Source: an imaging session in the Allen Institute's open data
# Inhibition at rest and on the run in the visual cortex of a novice mouse

When this mouse stopped running, most inhibitory neurons in its visual cortex wound down within ten seconds. For about half a minute little replaced them. Then two dozen cells near the surface, which running had held down, came back together and began to rise and fall in slow, shared waves that often broke when the mouse licked.

That late handover is one sign that the inhibitory network has more states than "on" and "off". The same flashed grating excited most cells during running but mainly interrupted them during rest. When the flashes ended, the cells surged to about twice their usual running level. And although the mouse was failing its task, the cells reported the changes it was meant to detect. So did its legs.

## The circuit and the experiment

Inhibitory neurons are a minority in the primary visual cortex, but they govern how strongly and when the other cells fire. Parvalbumin cells inhibit cell bodies, somatostatin cells inhibit dendrites, and VIP cells mostly inhibit other inhibitory cells. Layer 1, just under the surface, has its own types. Here the calcium indicator jGCaMP8s was targeted to all inhibitory neurons, so the classes were seen together but cannot be told apart. Any cell-type name below is a guess.

Eight planes, 400 µm wide and 30 to 302 µm deep, were imaged about 11 times a second for an hour in a four-month-old male. They held 475 cells after likely duplicates and cells at the image border were set aside. Activity is given as ΔF/F, the percentage rise of fluorescence above baseline, and differences in it as points.

The mouse was head-fixed on a wheel, at an early stage of learning to detect visual changes. A striped grating flashed for 250 ms every 750 ms. After ten or more flashes it turned by 90 degrees, and a prompt lick earned water. Licking too early postponed the change. The mouse earned only 30 of 265 possible rewards, and 22 further changes came with free water. It ran for a third of the hour, at about 17 cm/s, and it seldom ran and licked together: there was less than one lick bout a minute during running, against 10 otherwise. No pupil or eye measurements were available, so arousal can only be inferred.

## Running lifts most cells, but layer 1 only briefly

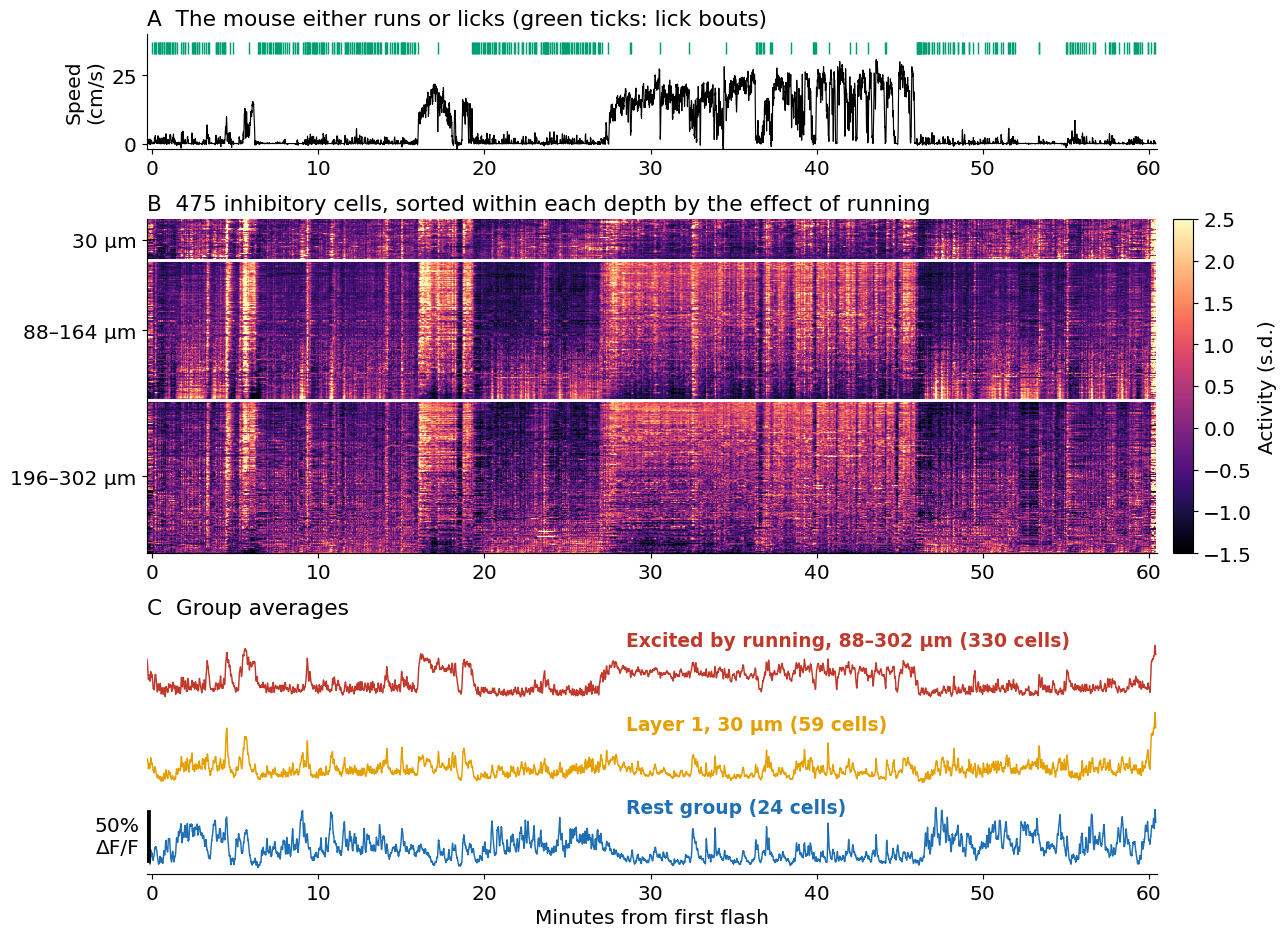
Running raised the activity of 348 cells (73%), by a median of 15 points, and lowered it in 51 (11%), judged against time-shifted copies of the running record. Each cell kept its habit: the effects measured in the earlier and later parts of the session correlated at 0.91. Five randomly chosen cells told running from stillness in 91% of held-out seconds, and ten cells in 97%.

Depth mattered. Running excited 73–90% of cells in each plane from 88 to 256 µm and 64% at 302 µm, but only 31% in layer 1. Layer 1 cells did answer the start of a run. In the first 20 seconds of the two longest runs they stood 12–14 points above their usual resting level. A minute or so later only 2–5 points remained, although the mouse was now running faster, and further rises came as passing surges. Deeper cells kept about two thirds of their initial rise.

Movement of the brain does not explain the broad pattern. If cells were sliding out of one plane and into the next, their two images should change in opposite directions. Of 40 cell bodies that lined up across neighbouring planes, 39 changed in the same direction in both, including five that dimmed.

Other work shows that noradrenaline fibres in the cortex are most active around the start of walking, whereas acetylcholine fibres stay active throughout (Reimer et al., 2016, Nature Communications). Layer 1 cells here resemble the first signal and deeper cells the second. That match is a guess from two runs, and widening surface vessels could also have dimmed the top plane.

## A small group returns late and moves together

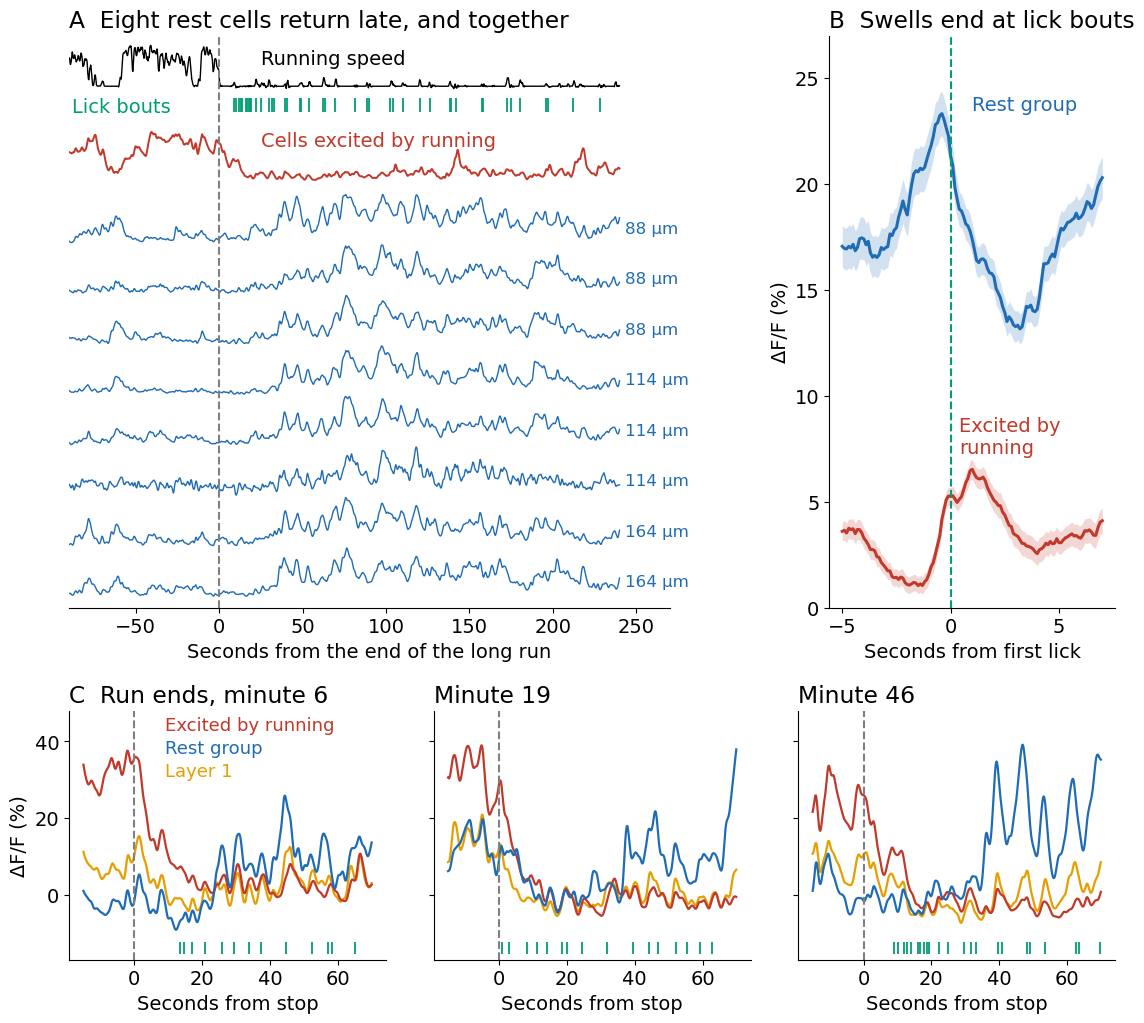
Among the 198 cells at 88–164 µm, running suppressed 24, or 12%. Call them the rest group. Their mean activity fell from 19% in stillness to 5% during running. The figure shows the eight most strongly suppressed, each scaled to its own range, and the whole group (blue) around lick bouts and at three stops.

These cells were chosen only for their depth and response to running, yet they also moved together while the wheel was still. The median correlation between two of them was 0.63, against 0.23 between running-excited cells at the same depths. Clearer signals explain part of that gap, since similarly bright running-excited cells correlated at 0.4–0.5. Distance hardly mattered: pairs more than 200 µm apart correlated at 0.61. Outside running periods the group produced 59 shared swells in 37 minutes, typically 7.5 seconds wide and 23 points high.

The swells were tied to behaviour. Between runs the mouse licked and shuffled every several seconds. The group climbed during the pauses and fell by about 9 points within three seconds of a bout's first lick. About 60% of swells crested just before or as a bout began, twice the share expected by chance. Licking was not the only link between the cells, because they still correlated at 0.56 in the two minutes or so spent well clear of any lick or shuffle.

Nor were the swells an echo of the whole network. With the fluctuations of the general population, the surrounding tissue and brain movement taken out, members still correlated at 0.46. During stillness their correlation with running-excited neighbours was about zero (0.04). They did have partners in layer 1, where 22 of 59 cells followed the group's average with a correlation above 0.5, against 7% of cells at 196 µm or below. The group may be the clearest part of a wider network near the surface.

The sharpest difference came when the three main running periods ended. The running-excited cells fell halfway to their resting level in 4–10 seconds. The rest group took 36–42 seconds to climb halfway back (26–44 seconds in raw fluorescence). Between the two lay a stretch in which both were quiet, as was layer 1. The mouse licked often in this gap, but similar licking at other times left the group at 10% or more, against about zero here. A mouse that stopped 20 seconds ago therefore had a different pattern of inhibition from one that stopped two minutes ago.

Because the rest group stays low after its neighbours have fallen quiet, direct inhibition by those neighbours is an unlikely cause. So is shading by blood vessels: in the gap the group lay 20 points below its resting level, and similarly bright neighbours only 3. A slowly clearing neuromodulator fits better. Acetylcholine activity is known to fade slowly after walking (Reimer et al., 2016). Inhibitory subtypes that prefer rest are known to express more inhibitory acetylcholine receptors, and they include certain parvalbumin, somatostatin, VIP and neurogliaform types (Bugeon et al., 2022, Nature). Any of these could be this group.

Two things temper the picture. Running did not silence the group completely, since it swelled 13 times during the 18-minute running period. Also, many members were bright and filled with indicator, which can slow a cell's signal. Filling alone does not make a rest cell, however: running excited 31 of the 47 bright, filled cells at these depths.

## The same flash interrupts at rest and excites on the run

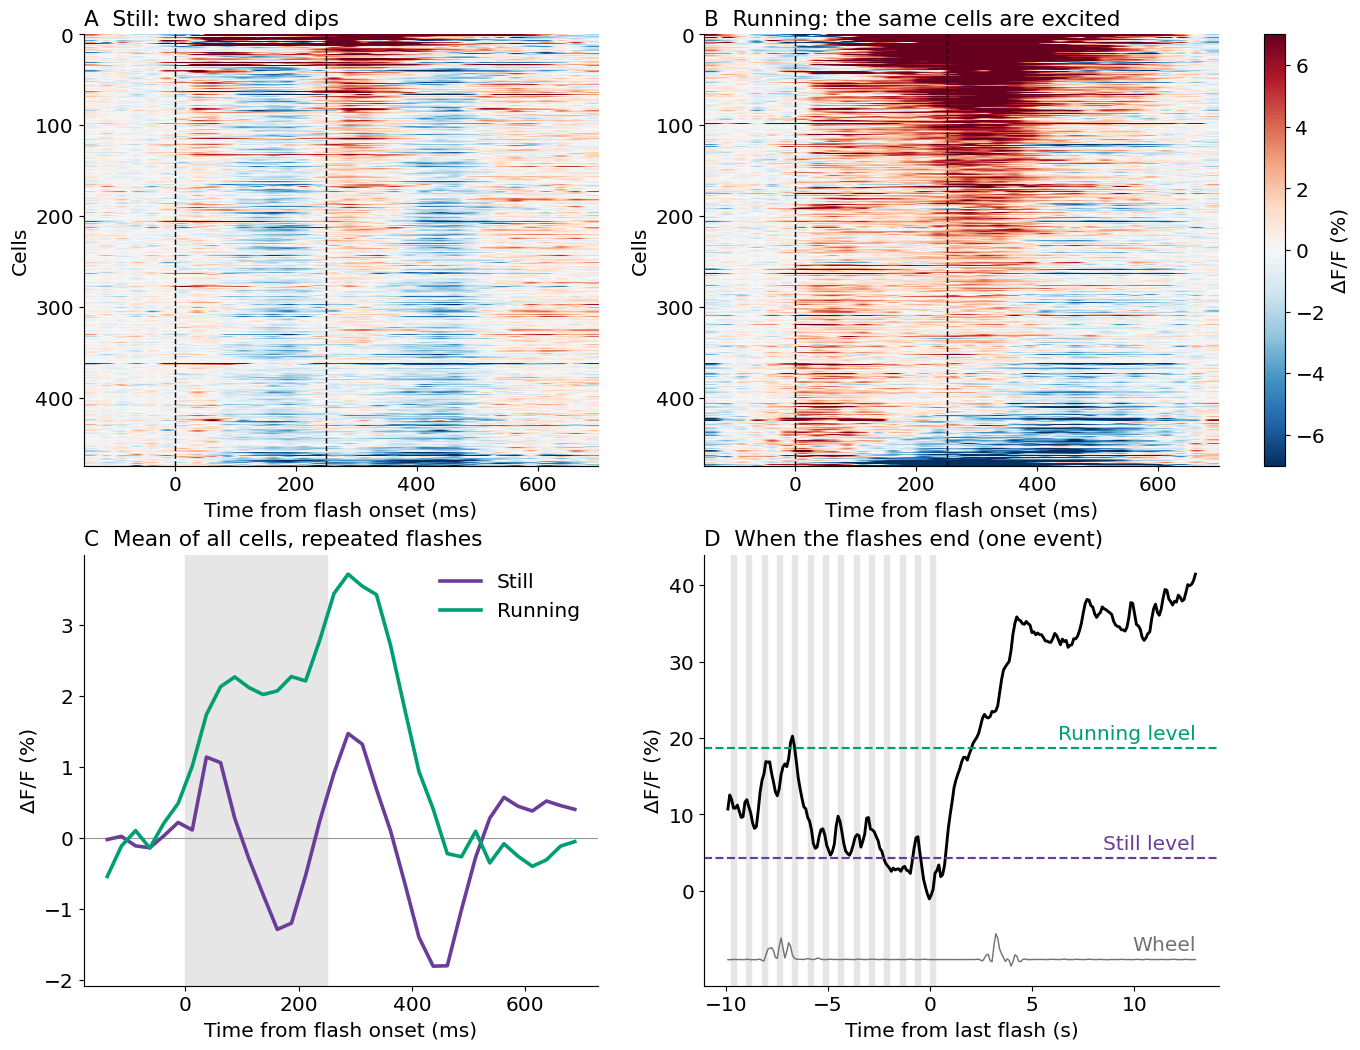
During running, a repeated grating excited 62% of cells and suppressed 9%, measured 100–400 ms after its onset. About half were still excited when the glow of surrounding fibres was subtracted in full, or when only flashes that did not slow the mouse were counted. In the still mouse the grating excited only 12% and suppressed 30%. The cells that stayed excitable at rest were mostly deep: 49 of the 58 lay at 196 µm or below. The upper panels show the same cells in the same order in both states.

The time course changed too, with timings good to a few tens of milliseconds. At rest, the population gave a small burst about 50 ms after the grating appeared and dipped at about 170 ms. It peaked again near 290 ms, just after the grating vanished, and dipped again at 450 ms. The dips were only about 2 points below the peaks on either side, but they were very widely shared. The first was reliable in 70% of cells and the second in 82%, from layer 1 to the deepest cells. During running the first dip shrank to under a third of its size and the second to about half, leaving a sustained response.

Stray screen light would look the same in both states, so it cannot produce this. The surrounding mesh of inhibitory fibres dipped as well, but 44% of cells kept the first dip even when that signal was subtracted in full.

A plausible mechanism is that each edge of the flash sends a volley into the resting cortex, after which the local network briefly loses its excitatory drive. Inhibitory cells of all kinds would then pause together. During running, steadier drive would fill in the pauses.

The peaks come about 250 ms apart, close to the period of a known 3–5 Hz rhythm that visual stimuli evoke in mouse cortex (Einstein et al., 2017; Gao et al., 2021, both Journal of Neuroscience). But the flash also lasted 250 ms, and there was little sign of such a rhythm apart from the part locked to the flashes. This session cannot separate a true oscillation from one pause after each edge.

## The network surges when the flashes end

After the last flash of the hour (panel D above), activity began to climb at about the time the next flash was due, while the wheel was motionless. A brief shuffle and a lick followed. From 5 to 13 seconds after the last flash, with the wheel still again, the population averaged 36%. Its usual level was 4% in stillness and 19% in running, and no motionless stretch of that length during the task had exceeded 21%.

The rise cut across the groups: 85% of all cells, and 20 of the 24 rest cells, were above their resting level. It was largest in layer 1, at 40 points. Cells that flashes had suppressed at rest tended to rise most, though the relation was modest (rank correlation 0.30). Activity was also raised before the first flash of the session, by 12 points, but the mouse was fidgeting then.

The network could reach this level with the flashes on. Twice in the first six minutes, as the mouse broke into movement, the population averaged 36–40% for eight seconds and layer 1 rose by about 35 points. What set the final surge apart was the still wheel.

High-contrast gratings are known to suppress VIP cells (Millman et al., 2020, eLife), so the stream of flashes may have been holding part of this network down. But this happened once, and a burst of arousal at the broken rhythm, or a change in screen brightness, would fit as well.

## A change reaches the cells and the legs, but rarely the tongue

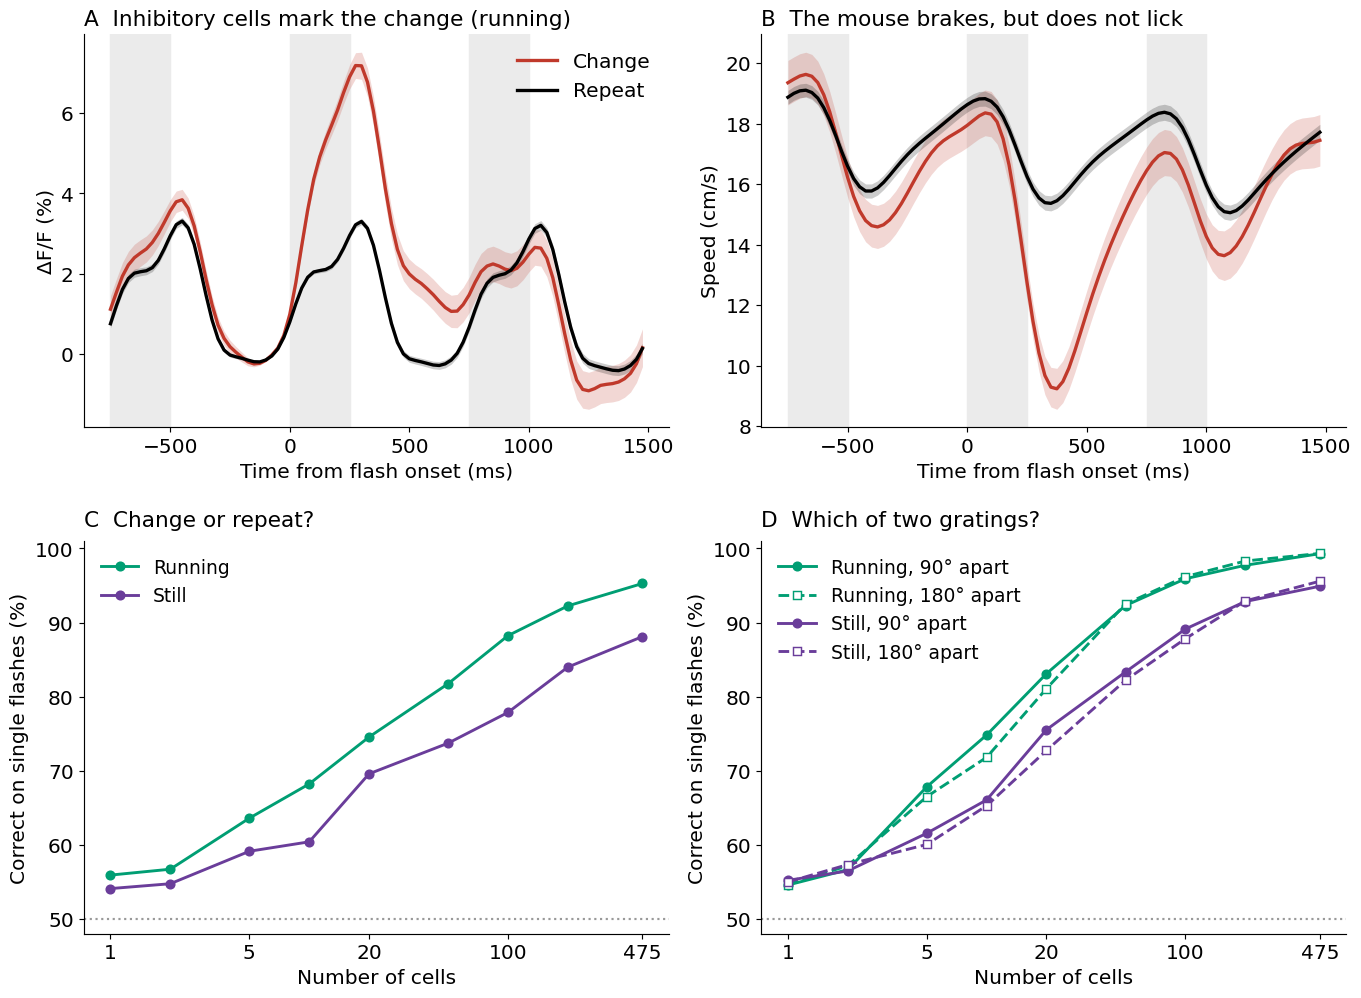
A new orientation raised the mean response during running from 2.3 to 5.5 points. It significantly increased the response of 44% of cells and reduced it in 3%. At rest it turned a net response of about zero into 1.8 points, with 19% of cells enhanced. The next flash drew no extra response. The enhancement was slightly larger after longer runs of repeats (rank correlation 0.22 in both states). Both features fit adaptation of inputs tuned to the old orientation, and neither requires the circuit to predict anything.

From a single held-out flash, 50 random cells told a change from a repeat 82% of the time during running and 74% at rest, where chance is 50%. All the cells together reached 95% and 88%.

The running mouse licked in time for none of 102 changes. Yet it reacted to them. Repeated flashes slowed it a little, on average from 18.6 to 15.5 cm/s. A change nearly halved its speed, from 18.0 to 9.7 cm/s, with the low point at about 370 ms. When not running it licked after 20% of changes and 11% of repeats. But it also licked after 8 of 35 sham changes (23%), which were timed like real ones with the grating left unchanged. Its licking gives no firm sign that it had grasped the task.

Braking cannot be what starts the neural signal. The cells separated changes from repeats by 150 ms, whereas the speeds diverged at about 220 ms, and the signal was present with the wheel still. Whether these cells help cause the braking is open. Larger early responses went with harder braking (correlation about 0.6), but only weakly (0.2–0.3) once prior speed, the grating shown and the time in the session were allowed for.

So the mouse's misses during running were not simply failures to see. The cells marked changes best in the state in which the mouse never earned a reward. The braking could be an inborn orienting reaction, or the first piece of a learned sequence of stopping and then licking.

## The cells distinguish more than orientation

The four gratings were set at 0, 90, 180 and 270 degrees. Two stationary gratings 180 degrees apart have the same orientation and should differ only in where the light and dark bars fall. Inhibitory cells are generally thought to pool many inputs and blur such detail.

Yet the population separated these pairs as well as it separated perpendicular ones (panel D above). During running, 20 cells scored 81% for gratings 180 degrees apart and 83% for gratings 90 degrees apart. Fifty cells scored 92% on both, and all cells 99%. At rest, about 100 cells were needed to approach 90%. A single cell averaged only 55%. The patterns held across states: those found at rest identified the two same-orientation pairs during running with 89% and 98% accuracy.

These scores include signal left over from earlier flashes of the same grating. From the rise to one flash alone, all the cells scored about 90% during running and 70% at rest, again equally for both kinds of pair.

The likely reason for this sensitivity is that a small patch of cortex views a small patch of the screen, so moving the bars changes what its inputs see. Consistent with that, the surrounding fibres carried almost as much information as the cell bodies. Individual preferences were nevertheless intermingled, with only a weak gradient across the field. Eye movements specific to each grating cannot be excluded.

The previous grating also left a trace. During running, the cells revealed which of two possible gratings had come before with 70–78% accuracy from about 2 to 7 seconds after the change, and fell to chance thereafter. This is weak evidence for memory. The trace was a fading copy of the old pattern, halved within a second and down to 12% after four. It was as readable between flashes as during them, and it barely altered the added response to later flashes. Slow clearance of calcium would look the same.

## What looks like a decision is mostly movement

The population began to brighten almost a second before unrewarded lick bouts, which might suggest preparation to act. But the wheel began to move at the same time, and the brain shifted. In all 16 cell bodies that lined up between the 238 and 256 µm planes, the upper image brightened more at the first lick, by 15 points against 1 on average. That is the signature of tissue moving vertically. One to two seconds later both images were brighter, by 12 and 8 points, so the bout does seem to be followed by real activity. The rest group's climb began earlier, with the wheel still, but may simply be its recovery from the previous bout.

Similarly, early responses were 1.4 points larger for changes that drew a lick than for changes that did not. But they were 1.7 points larger for ordinary repeats that happened to precede a lick. At this stage of learning, the population average shows no sign of a signal specific to successful detection.

## What this adds up to

In this one mouse, the inhibitory network carried an accurate account of the grating and its changes before behaviour made much use of it. That account rode on much larger shifts of state: running moved the average cell about six times as far as a repeated flash did. Those shifts ran on at least two clocks. Most cells below layer 1 stayed active through a run and wound down within seconds of its end. The rest group, and layer 1 with it, sank as a run wore on and stayed low for about half a minute afterwards. The most useful next step would be to learn the molecular identity of that group, and whether its return follows the narrowing of the pupil.

